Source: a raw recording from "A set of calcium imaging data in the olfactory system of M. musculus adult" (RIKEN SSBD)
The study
The collection holds in vivo two-photon calcium recordings (Olympus FV1000) from several stages of the adult mouse olfactory system, made to compare activity during nasal airflow (natural breathing, artificial sniffing or continuous flow) and during odors at several dilutions.

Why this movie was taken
It is trial 1 at airflow rate 100 (probably mL/min) in field posterior1; other trials cover this field at rates 50, 100 and 200. It films mitral/tufted cell dendrites in glomeruli of the olfactory bulb, labelled with GCaMP (variant not recorded; brighter when calcium rises). Both panels show the same 509 x 509 µm field, 1.99 µm per pixel. Left: fluorescence in gray, lightly smoothed. Right: dF/F against the mean of 0-9 s, 4 µm blur: black no change, red +30%, yellow +80%, white +150% or more, blue -25%, cyan -50%. 104 frames, 0.429 s apart, each a 3-frame running mean, 0.0 to 44.2 s of a 45 s recording. Airflow times are not recorded; onset near 13 s is only inferred from sampled trials; the end is unknown. No motion or bleaching correction; single sniffs cannot be resolved, and fast flicker or banding may be aliasing.

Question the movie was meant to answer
Does fluorescence in the glomeruli change around the time of nasal airflow, and if so where, when and in which direction?

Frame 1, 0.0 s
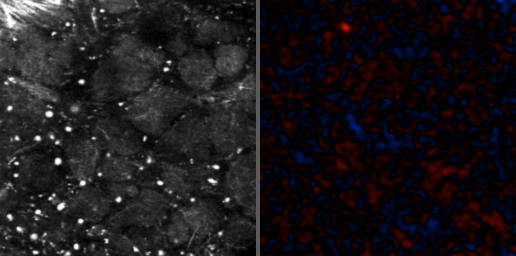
The field is the glomerular layer of the olfactory bulb, where each glomerulus gathers the axons of olfactory sensory neurons that express the same receptor. These axons release glutamate onto the apical tufts of mitral and tufted cells, and juxtaglomerular interneurons shape that drive, largely through inhibition. The GCaMP-labelled tufts appear as dim, rounded territories, the clearest about 60-80 µm across, separated by darker borders probably occupied by interneuron somata, glia and vessels. The compact bright spots may be labelled cell bodies or autofluorescent material; the fibrous bright patch at one corner could be nerve fibres or meningeal collagen.

Airflow can activate this circuit without added odor, because many sensory neurons also respond to mechanical force, as known from other work. The trial asks whether flow raises calcium in some tufts, or lowers it in others, probably through inhibition.

For now the network is at baseline. dF/F is a weak mottle around zero that fills no glomerulus, with faint rises and dips that look like noise or minor ongoing activity. One small focus stands out near the bright structures, and a single cell's activity or slight tissue movement could explain it. Low dF/F does not mean silent cells: tonic or breathing-linked firing is built into the reference.

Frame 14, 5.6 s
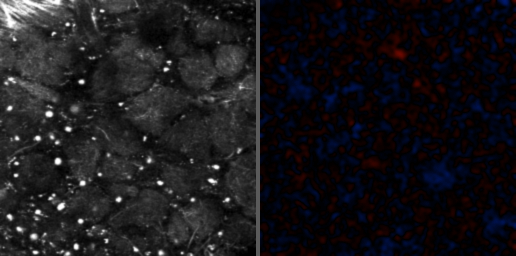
The network is still at baseline, with ongoing activity but no sustained change in any glomerulus. The mitral/tufted tufts keep the same resting GCaMP brightness, and the small dF/F fluctuations reverse within seconds.

Two are a little more than random mottle because they stay in place. Part of one upper glomerulus dips by about 5% around 1-2 s, then sits slightly above its mean at 4.7-5.6 s. A dim tuft in the lower right half is weakly raised at the start, low at 1.7 s, near or above its mean by 3.9 s and low again now. This could be spontaneous or breathing-linked drive to individual tufts, but slow sampling can turn fast sniff-locked calcium into such slow swings, and slight focus shifts could also contribute.

The focus noted at 0.0 s is gone within a second. Another peaks at 1.7 s beside a thin bright process and fades. The field moves sideways by less than 0.1 µm meanwhile, so brief activity in that process, or a small change of focus, fits better than lateral movement. An airflow response will have to exceed this variability and persist.

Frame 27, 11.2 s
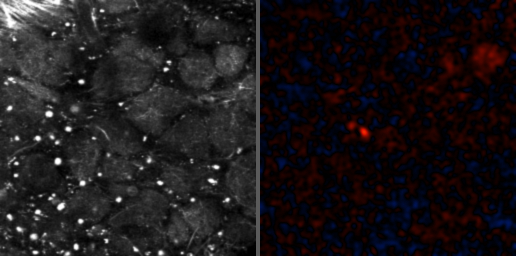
One mitral/tufted tuft now shows the first calcium rise that fills a glomerulus. The compact round glomerulus at the upper right is near baseline through 9.4 s, perhaps slightly raised at 10.3 s, and about 10% above its mean at 11.2 s. Its left-hand neighbour, the dim round tuft, rises more weakly, by about 4%. Filling one glomerulus fits shared receptor-specific input, probably glutamate from its sensory axons depolarizing many dendrites together. It precedes the inferred onset near 13 s, so it could be spontaneous or breathing-linked, or flow may have begun earlier; persistence will help decide.

Elsewhere the network stays at baseline. The dim tuft that was low at 5.6 s recovers by 6.4 s, and another dips only around 9.4 s.

The focus beside the thin bright process returns and strengthens to about +30% from 9.4 to 11.2 s. The field has shifted sideways by only about 0.1 µm, far too little to produce such a rise, so calcium entry into that process is the better reading, although a slight change of focus remains possible.

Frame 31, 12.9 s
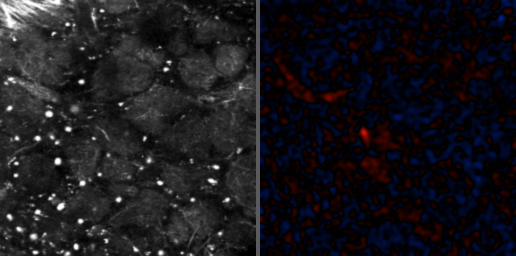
The first glomerulus-wide rise proves brief: calcium in the compact upper-right tuft falls from 11.6 s and is at or slightly below its mean by 12.4 s. That weakens the case for sustained flow drive and favours a short burst of spontaneous or breathing-linked sensory input, although slow sampling could also shape the swing.

Other tufts rise weakly in turn. A lower-central one is up by about 5% at 12.0-12.4 s and mostly back by 12.9 s, while two small territories near the centre stay slightly raised. Much of the right half dips faintly, too weakly to call inhibition.

A thin curved rise of about 10% also builds from 12.0 s along the lower border of the upper-left glomerulus, following a dark seam rather than filling a tuft. The field has moved sideways by less than 0.2 µm, too little to explain it, so calcium in a border process, a slight change of focus or a vessel changing calibre all remain possible. The persistent focus beside the bright process is likewise too strong for lateral drift and probably reflects local calcium or focus. No clear airflow response has appeared yet.

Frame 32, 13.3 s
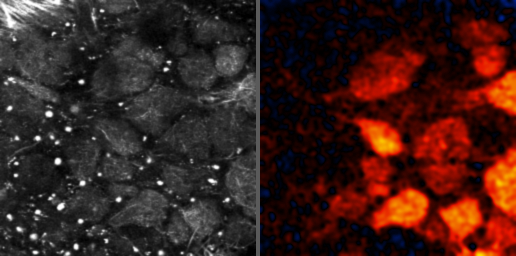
Many mitral/tufted tufts switch on together in the first clear, glomerulus-wide response. Within one frame, calcium rises about 50% or more in the small central tuft, two lower tufts and those at the right edge, and about 10-35% in several others, including the large upper one and the compact upper-right one. The raw GCaMP signal brightens inside the same outlines while the borders and bright spots hold still, so this is calcium entry rather than drift.

Such synchrony points to a shared trigger, probably airflow driving sensory axons to release glutamate. Its fit with the expected onset is only weak support, because that onset was itself inferred from such signals, and a strong sniff remains possible. The unequal rises fit receptor-specific input: in other work airflow activates the sensory axons of about half of glomeruli, to differing degrees (PMC13116878). Left-side glomeruli barely change and none clearly dips. Frame averaging blurs the onset, so the rise may still be incomplete.

The central tuft contains the bright process that was already active, so its dendrites may have received some drive earlier. The curved border rise persists at about +10%.

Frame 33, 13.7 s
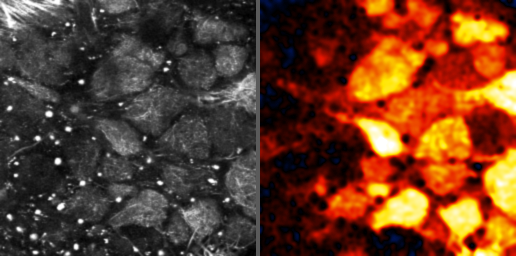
The response strengthens and recruits more glomeruli, as expected if flow keeps driving sensory axons to release glutamate onto mitral/tufted dendrites. The rise in the small central tuft more than doubles, reaching about +140%, and the lower and right-edge tufts reach or pass +100%. Frame averaging alone could make an abrupt onset double like this. The tuft near the upper-right corner instead climbs from about +15% to +90%, and the broad one below the large upper glomerulus from under +10% to about +45%, suggesting later or steeper recruitment, perhaps from weaker or slower input.

Selectivity remains: the compact upper-right tuft, first to rise at 11.2 s, climbs only from about +30% to +45%, its dim round neighbour and a dim right-hand tuft reach only +10-20%, and most left-side glomeruli barely respond. Faint rises between tufts may be periglomerular processes or out-of-focus neuropil. Several bright spots remain as unresponsive holes inside this activity, favouring autofluorescent material or silent somata. No glomerulus shows clear suppression.

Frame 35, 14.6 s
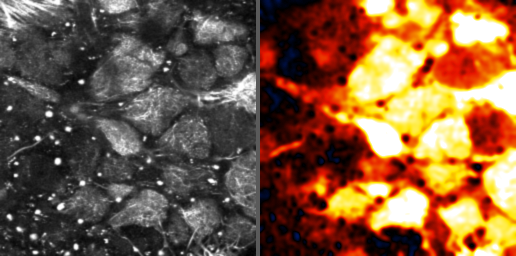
The response keeps growing, but glomeruli are now separating by time course. Late-recruited tufts catch up: calcium in the large upper glomerulus and the broad one below it climbs past +100%, the latter from about +40%, while the lower-left tuft roughly doubles its rise. This continued climb fits sustained sensory drive, although slow GCaMP kinetics and frame averaging also stretch it.

Other tufts have already turned. The compact upper-right tuft, the small one below the central tuft and the lower-right tuft peak near 14.2 s and slip by 14.6 s while their neighbours rise, which argues against a focus shift. Brief or adapting sensory input, or inhibition from juxtaglomerular interneurons, probably explains the early decline; breathing-linked modulation remains possible.

Activity also appears in labelled processes outside tufts. A thin one at the left rises to about +40%, probably calcium entering a dendrite that serves another glomerulus. Most left-side tufts and the dim right-hand one remain weakly responsive.

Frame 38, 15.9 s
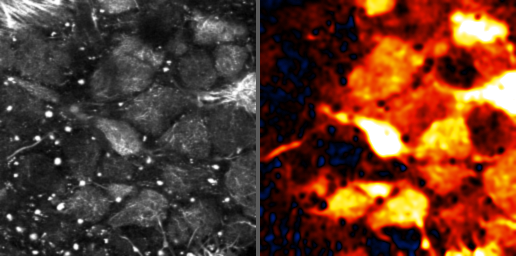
The glomerular response is splitting into transient and sustained tufts. Calcium falls in most mitral/tufted tufts, mainly after 15.0 s: the large upper glomerulus drops from above +100% to about +50%, and the broad one below it to about +30%. The lower-right tuft declines steeply too, and the dim round one beside the compact upper-right tuft returns to near baseline. This speed probably reflects a sharp loss of drive, through sensory adaptation, depressed glutamate release or juxtaglomerular inhibition. The late climb I read as sustained drive in the large upper and broad glomeruli was therefore brief.

The central and upper-right-corner tufts still sit at the top of the dF/F scale, but their raw GCaMP signal has lost about a fifth and a quarter of its peak rise since 14.6 s. They decline more slowly rather than holding steady, and the lower-left tuft also keeps most of its rise. Such differences between neighbours fit receptor-specific input or local inhibition better than focus drift. The thin left process also stays active, suggesting that its parent tuft is still driven. Flow may have ended, with calcium clearing at different rates. Left-side dips remain too faint and scattered to establish suppression.

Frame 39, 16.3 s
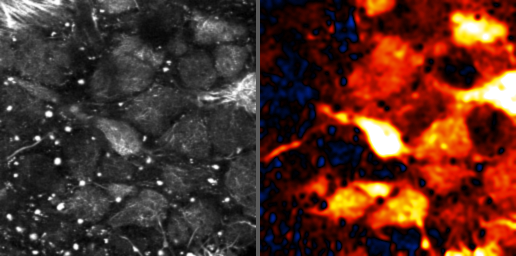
Calcium keeps clearing from the transient tufts, while the strongest glomeruli decline more slowly. The large upper glomerulus falls from about +50% to +35%, the broad one below it from about +30% to +15%, and the compact upper-right tuft also moves closer to baseline. The tuft between the central one and the right edge, until now among the stronger responders, drops from about +80% to +55%. These gradual falls resemble calcium extrusion and GCaMP decay after drive has weakened, though some input may remain.

The upper-right-corner tuft now slips out of saturation in places. The central tuft and the fibrous one at the right edge still exceed +150%, but their raw GCaMP signal has lost about a quarter of its peak rise. They are therefore fading too, which fits stronger or longer input that is already weakening. The dim round tuft dips only in patches, a weak hint of inhibition at most. The fibrous patch at the upper-left corner has stayed unresponsive, which favours collagen over active neurites.

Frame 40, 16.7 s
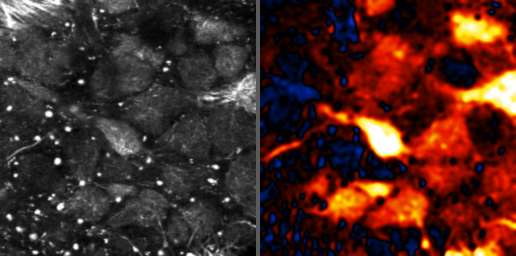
Calcium continues to drain from the transient tufts, and two territories now dip below their own baselines. The dim round tuft beside the compact upper-right one, patchy at 16.3 s, is faintly negative across most of its interior, by about 3%. Because the dip stays within that tuft's outline while its neighbours remain raised, local inhibition by juxtaglomerular interneurons or loss of its resting sensory drive is more plausible than a focus shift. It is small enough to be a baseline swing, so it needs to persist. An elongated left-side territory dips more, by about 8%.

The tuft between the central one and the right edge falls from about +55% to +40%, the large upper glomerulus from about +35% to +25%, and the lower tufts lose some signal too. The central and right-edge fibrous tufts still saturate, but over slightly smaller areas. Their raw GCaMP signal has lost roughly 30% and 35% of its peak rise, so even the strongest responders are clearly declining. The thin left process changes little.

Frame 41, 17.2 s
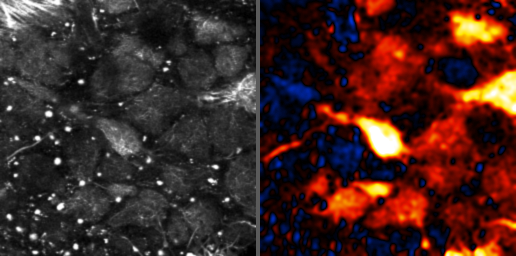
Calcium keeps leaving most responding mitral/tufted tufts, and the dips below baseline are becoming more convincing. The dim round tuft beside the compact upper-right one is now negative across nearly its whole interior, though only by about 5%, and its neighbours have not followed. A tuft just below and left of the central one also dips more evenly, by about 7%, and the elongated left-side territory reaches about -11%. The field has shifted sideways by about 0.7 µm since baseline, which changes the edges of bright spots but hardly the average of a whole tuft. Persistence within outlines therefore strengthens the case for juxtaglomerular inhibition or lost resting drive, although slow drift in baseline or focus could contribute.

The broad tuft below the large upper glomerulus is back at baseline, dipping slightly in patches. The tuft between the central and right-edge ones eases from about +40% to +30%, and the larger lower tufts also decline. The fibrous right-edge tuft has mostly dropped out of saturation, whereas the central one still exceeds +150% over most of its area. The raw GCaMP rise has fallen by nearly half at the right edge and by a third in the central tuft, which suggests longer-lasting input to the central tuft, or simply slower clearance.

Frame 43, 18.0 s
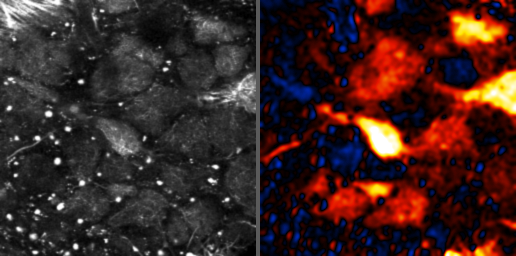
Part of the large upper glomerulus reverses its decline, which suggests that input to it has not simply ended. Calcium in its lower half climbs from about +20% to +30% by 18.0 s, while its upper half stays near +30%. The tuft between the central and right-edge ones also stops falling, and the compact upper-right tuft gains a little. Many other responders keep falling, so renewed sensory drive or relief from local inhibition is more plausible than a field-wide focus shift. The gain is small, and slow sampling of breathing-linked calcium could also produce it.

Elsewhere, the lower-left tuft eases from about +45% to +30%, the small tuft beside it also loses signal, and the weak right-hand responders approach baseline. The central tuft still saturates although its raw signal keeps easing, and the upper-right-corner and right-edge tufts change little, so they probably still receive input.

The dim round tuft stays slightly negative, as does the one below and left of the central tuft. The elongated left-side dip also persists at about -9%, which keeps suppression there plausible.

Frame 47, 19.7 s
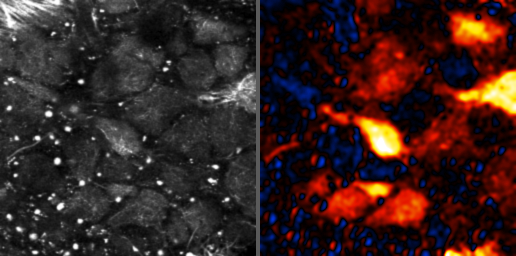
The central tuft, the strongest responder, keeps losing calcium: its saturated area shrinks steadily from 18.0 s to a small core by 19.7 s, and its raw GCaMP rise falls by another fifth or so, so its drive is probably weakening further. The upper-right-corner tuft also drops by about a quarter. The fibrous right-edge tuft changes only slightly over the same interval, which suggests that its input lasts longer.

The large upper glomerulus gave only a brief rebound, falling from about +30% back to +20%, so renewed drive there was at most short-lived and breathing-linked modulation is a stronger candidate. The tuft between the central and right-edge ones falls by almost half, to about +15%. In contrast, the two larger lower tufts and the wedge-shaped one between them regain a little calcium by 18.9-19.3 s and hold most of it, so a field-wide loss of focus cannot explain the falls. Separate receptor inputs or local inhibition could set these different courses, but so could one rhythm reached later by the scan in lower tufts.

The broad tuft below the large upper glomerulus stays at baseline. The tuft just below the central one dips by about 6%, and the dim round tuft stays near -4% without deepening. These could be weak inhibition or baseline drift.

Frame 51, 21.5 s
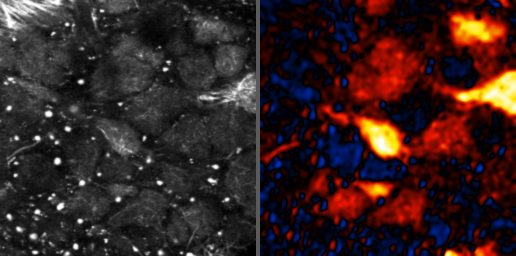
Upper and lower mitral/tufted tufts now move in opposite directions. The lower-right tuft halves, from about +40% to +20%, and its lower-left neighbour eases from about +35% to +25%, so the recovery I described at 19.7 s was short-lived. Meanwhile the upper-right-corner, compact and right-edge tufts recover modestly, the upper half of the large upper glomerulus stops falling and edges up from 20.6 s, and the tuft between the central and right-edge ones climbs from about +15% to +22%, mostly in the last frame. Opposite changes within unchanged outlines argue against a field-wide focus shift. Because the large upper glomerulus was also raised near 18.0 s, a shared breathing-linked rhythm, slowed by sampling and caught at different phases as the scan moves down, is a good candidate; shifting local inhibition is another.

The central tuft changes little overall, and with the right-edge and upper-right-corner tufts holding, some input probably continues there.

The tufts below and below-left of the central one stay negative at roughly -7%. Persistence beside strongly active neighbours makes juxtaglomerular inhibition more plausible, although lost resting drive or baseline drift could also explain it.

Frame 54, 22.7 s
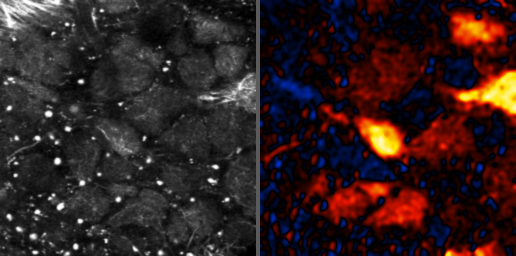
The driven mitral/tufted tufts share one rhythm, and their apparent trading of activity is mostly a matter of when the scan reaches them. Calcium in the large upper glomerulus falls from about +20% to below +10%. The tuft between the central and right-edge ones peaks near +25% at 22.3 s, then drops to about +15%, while the lower-right tuft recovers from about +20% to almost +30%. Swings of this kind recur about every 3 s from 17 s on, and their peaks come steadily later down the scan, by about 0.7 of a cycle from the first lines to the last. A true 3 s swing would be nearly synchronous across one scan, so a faster shared drive near 2 Hz, aliased by sampling, explains both period and offset. Breathing would fit, as would flow delivered in pulses.

The central, upper-right-corner and right-edge tufts lose calcium, and the wedge-shaped tuft beside the lower pair falls while the pair does not, so drive is also fading unevenly.

The dim round tuft stays near -4% and the elongated left-side territory deepens to about -12%, whereas the dip below-left of the central tuft shallows to about -5%.

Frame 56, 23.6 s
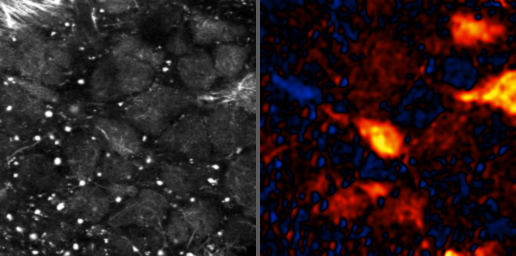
Mitral/tufted tufts across the field now mostly lose calcium together, as if their shared drive is weakening. The lower-right tuft falls from about +30% to +20%, undoing its latest recovery, and its lower-left neighbour also declines. The tuft between the central and right-edge ones drops from about +15% to +10%, while the large upper glomerulus stays low, below +10%. The strong responders follow: the central and right-edge tufts lose nearly a third of their dF/F, and the upper-right-corner tuft loses less. Fading airflow drive, adaptation or a shared trough of breathing-linked input could explain this; a renewed rise would favour breathing. The small wedge-shaped tuft beside the lower pair falls only slightly, so input still differs locally.

The broad tuft below the large upper glomerulus dips by only about 2%, and the elongated left-side territory stays near -10%, while the dip below-left of the central tuft disappears. Because these go different ways, uniform dimming or bleaching cannot account for everything; local inhibition or lost resting drive remains possible. The thin left process also fades, consistent with declining input to its parent tuft.

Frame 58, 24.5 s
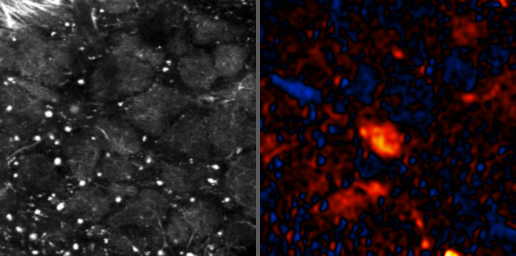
The shared drive now appears to collapse: the longest-lasting tufts lose most of their calcium together in under a second. The right-edge tuft falls from about +65% to +10% and the upper-right-corner one from about +50% to +10%, with the steepest loss around 24.0-24.5 s. The right-edge processes also dim in the raw GCaMP signal while bright spots hold still. About 11 s after the shared onset, this suggests that airflow ended, though a breathing-linked trough remains possible until activity stays low.

Such rapid clearance means that the right-edge plateau needed continuing input, and slow GCaMP decay alone probably cannot explain the earlier gradual declines.

The lower-right tuft and the one between the central and right-edge tufts are near baseline. The central tuft retains about +45%, the lower-left tuft holds near +20% and the wedge-shaped one eases to about +25%, so some drive or slower clearance persists locally.

The lower-left part of the large upper glomerulus and the compact upper-right tuft now dip by a few percent, and the dim round tuft remains near -4%, probably through lingering inhibition or baseline drift. The tuft below and left of the central one has instead crossed to about +5%.

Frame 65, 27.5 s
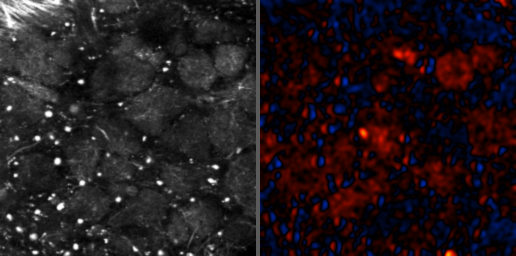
The last strongly driven tufts now run down, and no shared rise follows, which strengthens the case that airflow ended near 24 s over a breathing-linked trough. The central tuft holds near +45% at 24.9 s, then falls to about +30% by 25.7 s and +15% by 27.5 s; the lower-left tuft starts falling slightly later. This staggered decay fits GCaMP clearance, perhaps with brief residual local input. A spot at the central tuft's edge stays near +45% as the tuft fades; the sideways shift is too small to explain it, so calcium in one process or a change of focus is more likely.

The territories that were below baseline during the response now rise above it. The dim round tuft, left of the upper-right pair, goes from about -4% to +10%, the elongated left-side territory from about -12% to +7%, and the tuft below and left of the central one to about +5-10%; the compact tuft also rises, to about +7%. Release from inhibition, or resting drive returning once flow stops, would explain the reversal. The field's sideways shift began during the response and has not reversed, so it cannot account for this, though a focus change could contribute. The tuft right of the central one dips only faintly.

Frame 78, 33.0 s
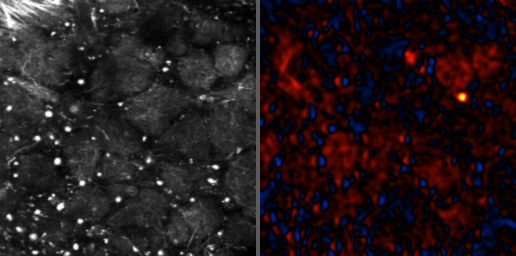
The mitral/tufted network stays out of its shared, driven state and shows only weak, local activity. No common rise has returned for nearly 9 s, which further weakens the breathing-trough alternative to airflow ending near 24 s. The dim round tuft, formerly below baseline, climbs to about +17% near 29.2 s and eases to about +10%, with its compact right-hand neighbour close behind. The dim tuft in the lower right half, seen swinging before the response, peaks at about +15% at 30.0-31.3 s as the upper-right pair declines, so separate spontaneous or breathing-linked inputs are likely. The lower-right tuft dips by about 4% and recovers, suggesting passing inhibition or a baseline swing.

A spot just below the dim round tuft switches on from about 30 s and is near +100% by 32 s. It brightens in raw GCaMP with faint line-like rises alongside, suggesting calcium in one juxtaglomerular cell or process, although a fibre moving into focus is possible.

The focus at the central tuft's edge disappears by 33.0 s while the sideways shift persists, so a calcium event ending or a change of focus fits better than lateral drift. Fibrous strands in the upper-left glomerulus also brighten by 33.0 s, through either dendritic calcium or a slight focus shift.

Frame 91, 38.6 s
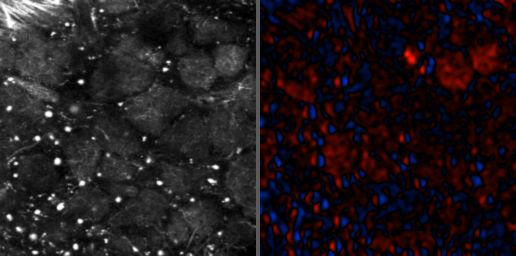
The mitral/tufted network remains in its undriven state, and local calcium events come and go without recruiting the field. The spot just below the dim round tuft fades steadily after 33.0 s and is gone by 36.0 s. Nearby bright spots keep the same opposite-signed edges, so lateral shift hardly explains this; a transient in one juxtaglomerular cell or process clearing its calcium is more likely.

The dim tuft in the lower right half rises again to about +15% at 33.9 s, then fades. Around 36.0 s it and the raised left-central tuft are near baseline and the dim round tuft has eased to about +7%; the latter two partly recover by 36.9 s. This could be a shared trough in breathing-linked input, but a brief focus or brightness change is equally possible.

By 38.6 s the dim round tuft and its compact right-hand neighbour are both near +10%, suggesting continued spontaneous input. The upper-left strands have partly faded, which does not separate dendritic calcium from focus shift.

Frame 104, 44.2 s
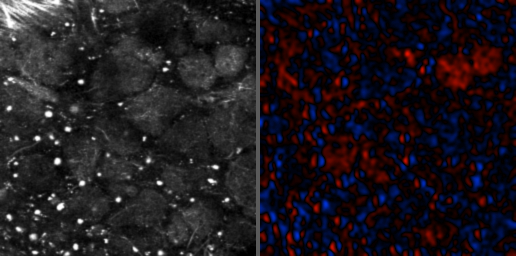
The mitral/tufted network ends the trial undriven, with weak, local calcium changes. The dim round tuft and its compact right-hand neighbour are near +10% at 38.6 s, but the compact one falls to about +4% by 40.3 s while the dim round one stays up slightly longer. Both then recover, to about +10% at 44.2 s. The left-central tuft fades and rises again by 43.3 s, when the dim tuft in the lower right half is also up, and the lower-left tuft has a brief rise near 41 s. Separate spontaneous inputs, perhaps with shared breathing-linked drive, fit best.

The upper part of the large upper glomerulus dips by about 6% at 41.2-42.5 s and then recovers, so passing inhibition is possible, as is a small focus change. A spot at its upper-right edge switches off by 41.2 s and partly returns, through local calcium or focus shift.

With no shared rise for about 20 s, the 13-24 s response was probably airflow-driven: mostly increases, unequal between glomeruli, some brief and some sustained. The dips were small, about 5-12%, but lasted through most of the response in the same few territories and reversed when it ended, so weak suppression is likely, though its cause is unproven.

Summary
Olfactory sensory neurons expressing the same receptor converge on one glomerulus and excite its mitral/tufted tufts, while juxtaglomerular interneurons restrain that drive. Until about 13 s the GCaMP-labelled tufts stayed at baseline, apart from brief rises such as one of about 10% in the compact upper-right tuft at 11.2 s. At 13.3-13.7 s calcium rose together in many tufts, to about +140% in the central one, while most left-side glomeruli barely responded. The tufts then diverged. Many, including the large upper glomerulus, lost most of their signal by 16-17 s, probably through sensory adaptation, synaptic depression or inhibition. The central, right-edge and upper-right-corner tufts declined from about 14.6 s too, but stayed active for about 10 s. The last two collapsed within a second around 24.0 s, and the central tuft had mostly faded by about 27.5 s. A few territories dipped below baseline during the response and rose above it afterwards. Only weak local activity followed to 44.2 s, with no shared rise. Swings every 3 s or so during the response follow the scan lines, as a shared drive near 2 Hz would when sampled slowly.

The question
Largely yes. Fluorescence clearly changes in specific glomeruli, mostly upward. The contrast between 0.0 and 13.7 s shows the onset and its selectivity, 17.2 and 23.6 s show that only some tufts stay driven, and 44.2 s shows the return to near baseline. The rise fills tuft outlines while the field moves sideways by only about 1 µm, so it is calcium rather than drift. Dips are small, about 5-12%. In all four trials at this rate the right-edge tuft turns on at 13.3 s and collapses around 24 s, so a timed stimulus is far likelier than chance sniffs. That it is airflow remains inferred, because flow times are unrecorded. In the one trial checked at each other rate, the right-edge and corner tufts sustain much less at 50, and lower and broad tufts sustain more at 200; this suggests, without proving, that duration depends on flow.

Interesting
1. Neighbouring glomeruli give brief or sustained responses to what is probably one stimulus. Receptor-specific mechanosensitivity or adaptation, or local inhibition, could set this. I am confident of the difference, not the cause. Imaging sensory axon terminals alongside the tufts, with GABA receptors blocked, would separate these.

2. The left, dim round tuft of the upper-right pair rises weakly at 13.7 s, sits near -5% at 17.2 and 23.6 s, and is about +10% at 44.2 s. The same dip and later rise appear in all six trials checked, across three flow rates, whereas the sideways shift does not reverse. Inhibition from active neighbours, then release, or resting drive lost and regained, are both possible. Confidence is good that it is locked to the response, low for its cause. Recording sensory input to this glomerulus would test it.

3. A thin process at the left is active at 17.2 s amid weakly responding tufts and fades by 23.6 s. It responds in the other trials too. It may be a dendrite serving another, driven glomerulus. Confidence is good for calcium, low for its origin. Tracing it through a z-stack, or filling the cell, would identify its parent tuft.

